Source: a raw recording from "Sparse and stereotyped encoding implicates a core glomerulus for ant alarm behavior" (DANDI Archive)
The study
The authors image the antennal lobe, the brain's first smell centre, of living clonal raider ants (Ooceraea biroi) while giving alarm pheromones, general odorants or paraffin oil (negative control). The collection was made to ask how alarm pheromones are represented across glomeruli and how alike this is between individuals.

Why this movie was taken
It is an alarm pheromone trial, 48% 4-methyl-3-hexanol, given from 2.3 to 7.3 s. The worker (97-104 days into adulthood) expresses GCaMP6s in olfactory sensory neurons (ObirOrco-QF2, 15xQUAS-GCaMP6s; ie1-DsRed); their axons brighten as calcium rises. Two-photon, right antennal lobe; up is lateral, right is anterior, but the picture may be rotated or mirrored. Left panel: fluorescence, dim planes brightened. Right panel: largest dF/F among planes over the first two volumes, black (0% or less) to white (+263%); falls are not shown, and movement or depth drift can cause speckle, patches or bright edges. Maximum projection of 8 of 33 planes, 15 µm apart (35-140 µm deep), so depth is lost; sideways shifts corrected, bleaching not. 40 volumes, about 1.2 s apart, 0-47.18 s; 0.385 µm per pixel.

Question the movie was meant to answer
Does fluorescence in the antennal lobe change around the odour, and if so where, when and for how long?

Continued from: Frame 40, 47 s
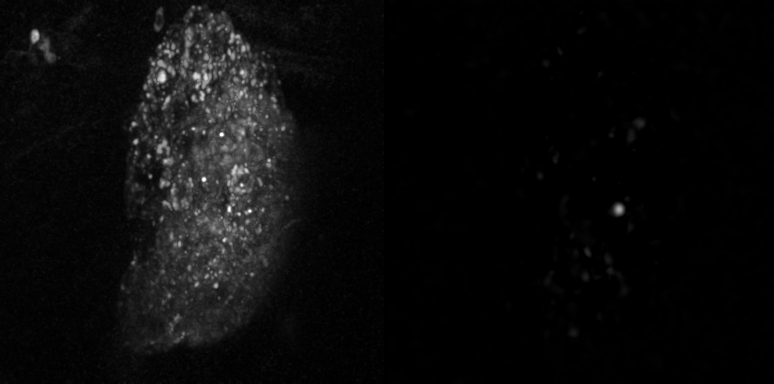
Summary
Olfactory sensory neurons carry odour input from the antenna to glomeruli of the antennal lobe, where they drive projection neurons and local interneurons. GCaMP6s reports calcium in the sensory axons only. Before odour, the terminals were at rest, with faint patches that set the noise level. The pheromone opened at 2.3 s. By 6 s calcium was rising in two compact domains in the presumed anterior half of the lobe, probably single glomeruli or small groups. Both strengthened to a plateau at about 8-12 s, beyond valve closure at 7.3 s. A pair of spots at the medial end, peaking near +200%, and weaker curved bands rose and faded with them, so they are probably weaker responding glomeruli. The lateral domain began dimming by about 16 s, and volumes at matched depth (11, 21 and 24 s; 19 and 23 s; 28 and 33 s; 38-40 s) show slow clearance from both main domains. By 47 s the lateral domain was a faint remnant and the medial body barely visible, while a small spot on the medial body's posterior-lateral edge stayed raised. Repeated depth shifts probably caused the flickering arc at the lateral end and a compact spot beside the bands, both already present before the response.

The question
This movie answers it largely. Yes, fluorescence rises after the odour: two domains absent at 0 s and 5 s appear by 6 s, are strong in both panels at 10 s, persist at 21 and 28 s, and have mostly faded by 47 s, falling to half by about 24-30 s. The medial end responds too, starting at 6-7 s and falling to half sooner, at about 20 s, though depth shifts affect that figure. The curved bands probably respond weakly: at similar depths they were clear at 12-15 s and almost gone by 38-46 s, whereas the lateral-end arc hardly changed. The exact decay is not clear, because of depth shifts, the map's ceiling and an overall dimming of nearly a fifth. Three other ants given this odour, at 48% or 3%, also responded at a few sites that began at about 6-8.5 s, with the strongest staying above half until about 25-28 s. One trial without its paraffin oil control cannot show pheromone specificity, and falls are not displayed. Sparse input fits earlier work on related alarm pheromones in this species, which engaged a handful of some 500 glomeruli [PMC11265976].

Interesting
1. Calcium outlasts the pulse far longer than GCaMP6s decay usually explains. Odour may linger, or neurons may keep firing, perhaps prolonging the alarm signal. The persistence is fairly certain, and a similarly slow decay in another ant at 3% argues against a high dose alone. Its cause is not known. Photoionisation measurements at the antenna, sensillum recordings and calcium imaging with brief electrical stimulation of the nerve would separate these.

2. The posterior-lateral spot outlives its neighbours: at similar depths it had roughly halved between 11 and 47 s, while the lateral domain lost nearly all its signal. It is only 2-3 µm wide, so it may be a knot of terminals or entering axons that clear calcium slowly rather than a separate glomerulus. I am unsure, since its brightness also changed with depth. Three-dimensional registration, finer depth sampling and a dose series would test this.

3. Terminals of the medial body form a ring about 10 µm across around a darker core, clearest at 11, 21 and 24 s, and the bright resting cluster between the two domains shows a similar ring before odour. This suggests axons that fill mainly the glomerular rim, as in honeybees, where the core is free of them [PMC3807565], and in hornets [PMC5469875]. Confidence is moderate, because the medial ring came and went with depth. High-resolution stacks with a synaptic stain and labelled projection neurons would show whether the core holds other neurites.

